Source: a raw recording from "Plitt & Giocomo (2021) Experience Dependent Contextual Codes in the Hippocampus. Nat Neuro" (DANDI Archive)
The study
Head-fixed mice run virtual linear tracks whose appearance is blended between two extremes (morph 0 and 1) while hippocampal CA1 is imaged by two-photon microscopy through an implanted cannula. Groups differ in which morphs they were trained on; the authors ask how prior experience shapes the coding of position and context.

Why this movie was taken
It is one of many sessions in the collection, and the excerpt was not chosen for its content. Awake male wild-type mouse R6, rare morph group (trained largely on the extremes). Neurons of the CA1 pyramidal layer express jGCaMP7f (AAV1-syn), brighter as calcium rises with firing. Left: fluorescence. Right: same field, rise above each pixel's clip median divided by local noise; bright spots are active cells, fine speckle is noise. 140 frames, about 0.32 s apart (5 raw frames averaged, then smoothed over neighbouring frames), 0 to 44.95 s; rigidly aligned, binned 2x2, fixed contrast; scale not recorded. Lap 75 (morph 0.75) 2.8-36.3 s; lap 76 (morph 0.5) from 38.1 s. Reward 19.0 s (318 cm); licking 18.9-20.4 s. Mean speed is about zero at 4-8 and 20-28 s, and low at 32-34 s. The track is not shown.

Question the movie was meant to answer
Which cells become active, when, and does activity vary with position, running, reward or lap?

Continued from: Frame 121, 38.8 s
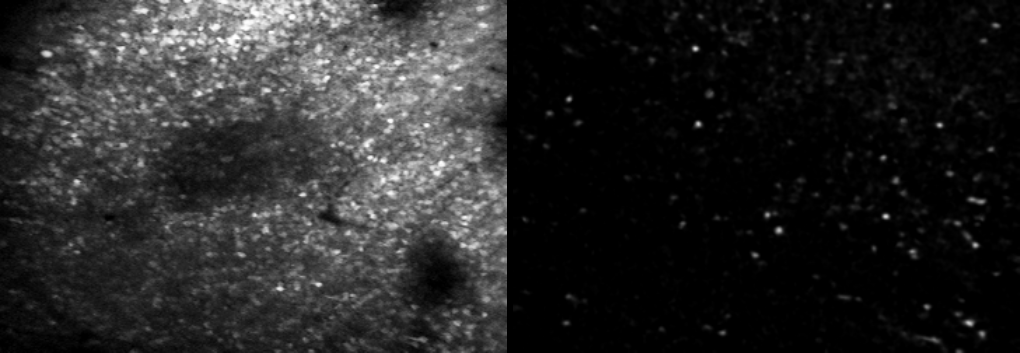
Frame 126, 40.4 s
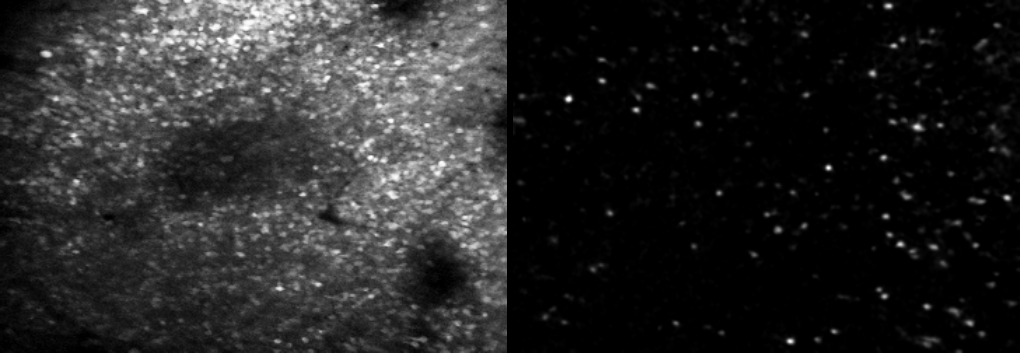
CA1 recruits a new active set one to two seconds into lap 76, ending the near-stall of the last note. On the right, a cell beside the fading one bright at 38.8 s is faintly detectable at 39.1 s and climbs to 40.4 s. One at the right edge rises alongside it, and two more follow from about 39.5 s, one higher up and one just left of this group. Several upper-left cells and one at the lower edge are clear by 40.1 s. Late-lap cells below the branched neuron's earlier position and in the lower-right corner keep fading.

These staggered, scattered onsets fit place cells with fields early on the track, the mouse being at about 63 cm by 40 s, though lap onset or arousal could also recruit them. Morph 0.5 is the most ambiguous context, but one lap cannot show whether it matters.

The tissue blurs briefly at 39.5-39.8 s, yet the newcomers strengthen through the blur and as it sharpens, and the lower-edge streak fades, so neither blur nor a lasting focal shift explains them.

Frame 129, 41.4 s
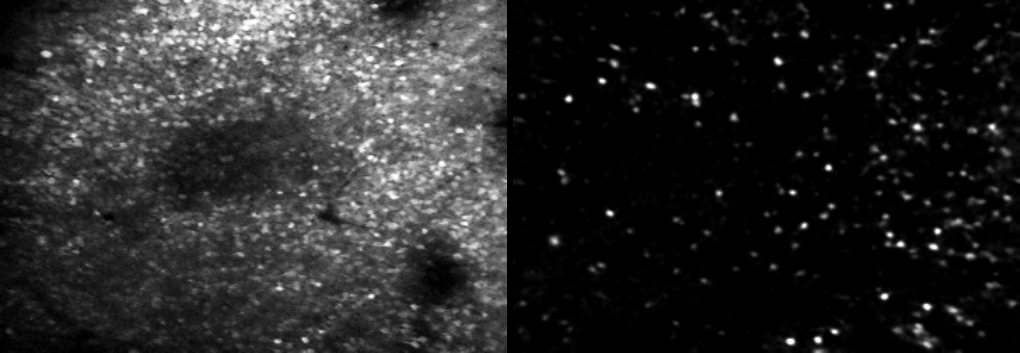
CA1 recruitment accelerates about three seconds into lap 76: cells join across the field much faster than others drop out. In the right-hand group, one cell is barely detectable at 40.4 s, clear by 40.7 s and among the brightest by 41.4 s; a neighbour beyond it follows only from about 41.1 s. A cell near the top centre switches on by 41.1 s, a close pair in the upper left brightens, and cells at the lower edge and lower left strengthen from 40.7 s. Just above the lower-right dark patch, one cell of a touching pair strengthens while the other fades, so the rise is selective even between neighbours.

Across each third of a second here, more than twenty cells start rising, well beyond what independent timing would give. The mouse's sampled track position hardly changes meanwhile (63 cm at 40 s, 64 cm at 42 s), although the speed record shows movement, so a sweep through many place fields is a poor explanation. Fields clustered at this one stretch, a rise in arousal or excitability, or the encounter with a new context fit better. Labelled cells in general regain only a few per cent of contrast, so focus is not the cause. Whether morph 0.5 contributes remains untestable here.

A curved streak on the right follows a dark, vessel-like line, so slight tissue shift or a change at the vessel edge is likelier than an active process.

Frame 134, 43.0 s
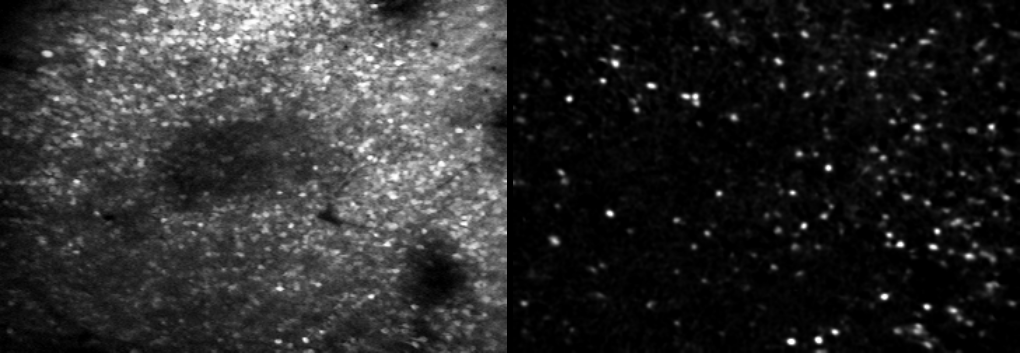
CA1 moves from rapid recruitment to a largely sustained active set about five seconds into lap 76, with only a few strong cells exchanged. Most right-hand cells, the three bright cells at the lower edge and those around the lower-right dark patch hold through 43.0 s. Calcium clears over several seconds here, so this steadiness reflects the recent burst of recruitment and need not mean continued firing.

Exchange continues mainly in the upper left. One cell, still rising at 41.4 s, is among the brightest by 43.0 s, while its neighbour below dims. The close pair gains a strengthening third cell alongside. The top-centre cell that came on by 41.1 s is already fading. Opposite changes between neighbours argue against a focal shift and fit cells with different place fields. After 42 s the mouse moves on from about 64 cm, so new fields are being entered.

The faint speckle spreading from 42.4 s is probably slight motion or noise, not new firing.

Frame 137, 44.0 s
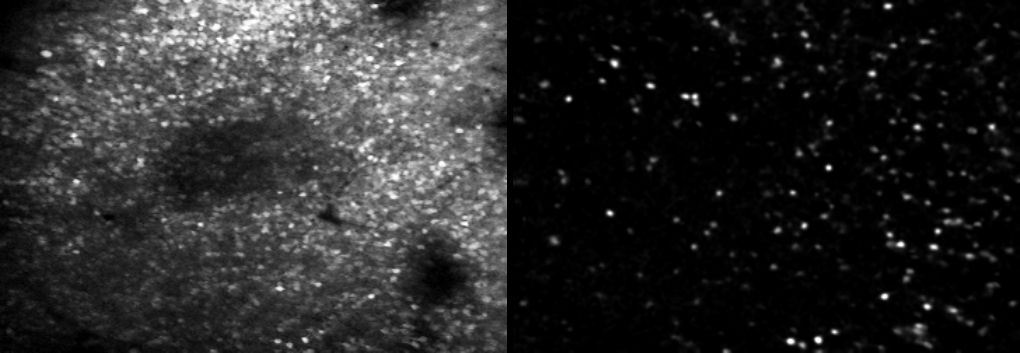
CA1 largely holds its active set about six seconds into lap 76, with a slow drift toward weaker cells and a few recruits. The close group in the upper left, the lower-edge trio and the brightest right-hand cells persist, as slowly clearing calcium would allow without further firing. The upper-left cell that rose to 43.0 s also stays bright, while a cell at the left, below the left-hand cluster, fades steadily, as do several others in the upper left.

Among the recruits, a cell directly above a steadily bright one right of centre is faint at 43.7 s and clear by 44.0 s. A far-upper-left cell also emerges, and on the right a neighbour brightens beside an already active cell. The pair beside the lower-right dark patch, which switched on early in lap 75, begins to rise again as the mouse goes from 64 toward 172 cm. Its first onset came at roughly 67-85 cm, so the positions are comparable but not identical. Return of the same cells in the same part of the track is what place coding predicts, though a pair alone could be chance.

The speckle subsides while the bright somata hold, supporting its reading as motion or noise.

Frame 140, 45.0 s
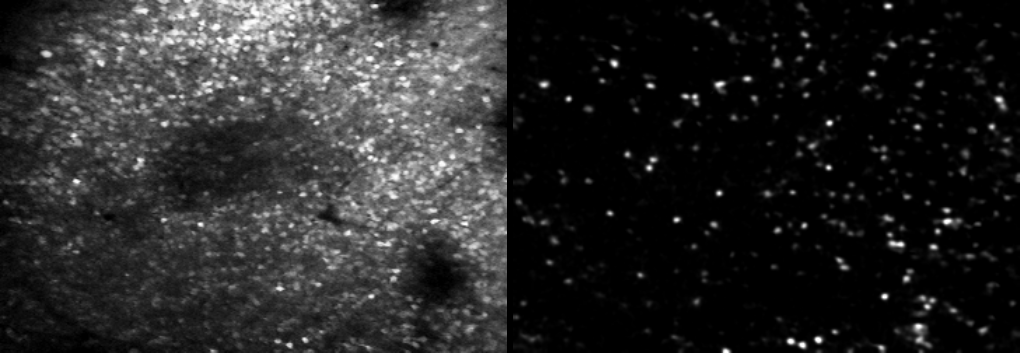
CA1 ends the clip by recruiting again, about six to seven seconds into lap 76, reversing the slow thinning of the last note. Two neighbouring cells above the central dark patch are weak to moderate at 44.3 s and among the brighter cells by 44.6 s, and a close pair left of that patch rises with them. Near the right edge a touching pair climbs over the same interval, and beside the lower-right dark patch the dim partner of a steadily bright cell catches up. The lower-edge trio holds, while a cell at the left, below the left-hand cluster, keeps fading. Some 25-30 cells rise most steeply in each of two successive frames, more than independent timing would give.

Many are returning cells. Of about 60 that rise after 42.4 s, 25 had also risen at 9.4-15.6 s in lap 75, over an overlapping stretch of track, where about 10 would be expected by chance; only two had risen in the late part of that lap, although the mouse ran there too. This fits place fields shared between morphs 0.75 and 0.5 better than running or arousal alone.

The last two frames are almost identical, probably from smoothing at the clip's end, so they do not show a plateau.

Across the clip, CA1 exchanged cells during running and rest, without a common burst at reward delivery. One full lap and a fragment suggest a position code but cannot measure its fields or the effect of morph.

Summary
CA1 pyramidal cells fire sparsely under CA3 and entorhinal drive and local inhibition, so few of the many labelled neurons raise calcium at once. jGCaMP7f showed that active set changing continually, with active cells scattered among silent neighbours. Rises date firing best, because signals took about five to six seconds to halve in this mouse, against under a second in GCaMP6f recordings from the same collection; a spot that stays bright need not still be firing. Cells joined as the mouse stopped near the track's start (3.6-5.2 s) and during that stop, then about 11.6 s as it sped up again. Another set rose toward reward from about 17.5 s, without a common burst at delivery (19.0 s). Some thirty cells then rose almost together at 21.3 s, just after licking ended. Turnover continued through this second stop, where a branched neuron brightened from about 24.6 s. More cells joined at 33-34 s, at a third stop near 398 cm. Recruitment nearly stalled between laps (36-38.8 s). Lap 76 brought strong recruitment at 40.1-41.4 s and again near the end, partly by cells from the early part of lap 75.

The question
The movie answers this in part. It shows clearly which cells become active and when. Activity depends on position, to judge from the repeat: of about 60 cells rising after 42.4 s in lap 76, 25 had risen at 9.4-15.6 s in lap 75, over an overlapping stretch, where about 10 were expected by chance, and only two had risen late in lap 75. Running alone is a poor explanation, since the fast run between laps recruited little, yet turnover at standstill (6-8, 22-27, 33-34 s) shows that progress along the track is not required either. The cells of the first two stops, at 5 and 321 cm, overlapped no more than chance, so no general immobility set appeared. The lower-right corner cell began rising before licking and reward, so neither started it; the group at 21.3 s could be a delayed reward response, but one reward cannot show it. The shared cells suggest that morphs 0.75 and 0.5 use partly the same map, but one full lap and a fragment cannot establish place fields or an effect of morph.

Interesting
First, the same cells returned in the early part of both laps (9.4-15.6, 42.4-45.0 s) although the track's appearance differed. They probably have place fields common to both morphs. Confidence is moderate, because only one repeat exists and position was sampled coarsely; many laps at each morph, with speed matched, would test it.

Second, different cells came on at the left edge and below the left-hand cluster in the two stops (5.8-8.1, 22.3-24.6 s). This fits a code for the stopping place, as reported for CA1 place cells during immobility in other head-fixed mice (PMC13400744), but elapsed time or ripple reactivation could also differ between stops. Confidence is moderate to low; repeated stops at one place, with field-potential and pupil recording, would separate these.

Third, recruitment came in bunches (11.6, 21.3, 40.1-41.4, 44.3-44.6 s), with more cells starting together than independent timing gives. A shared change in drive, such as arousal, the end of licking or ripples at rest, may gate which place-tuned cells respond. I am confident of the bunching but not of its cause; a faster indicator with simultaneous field-potential and face recording would test it.

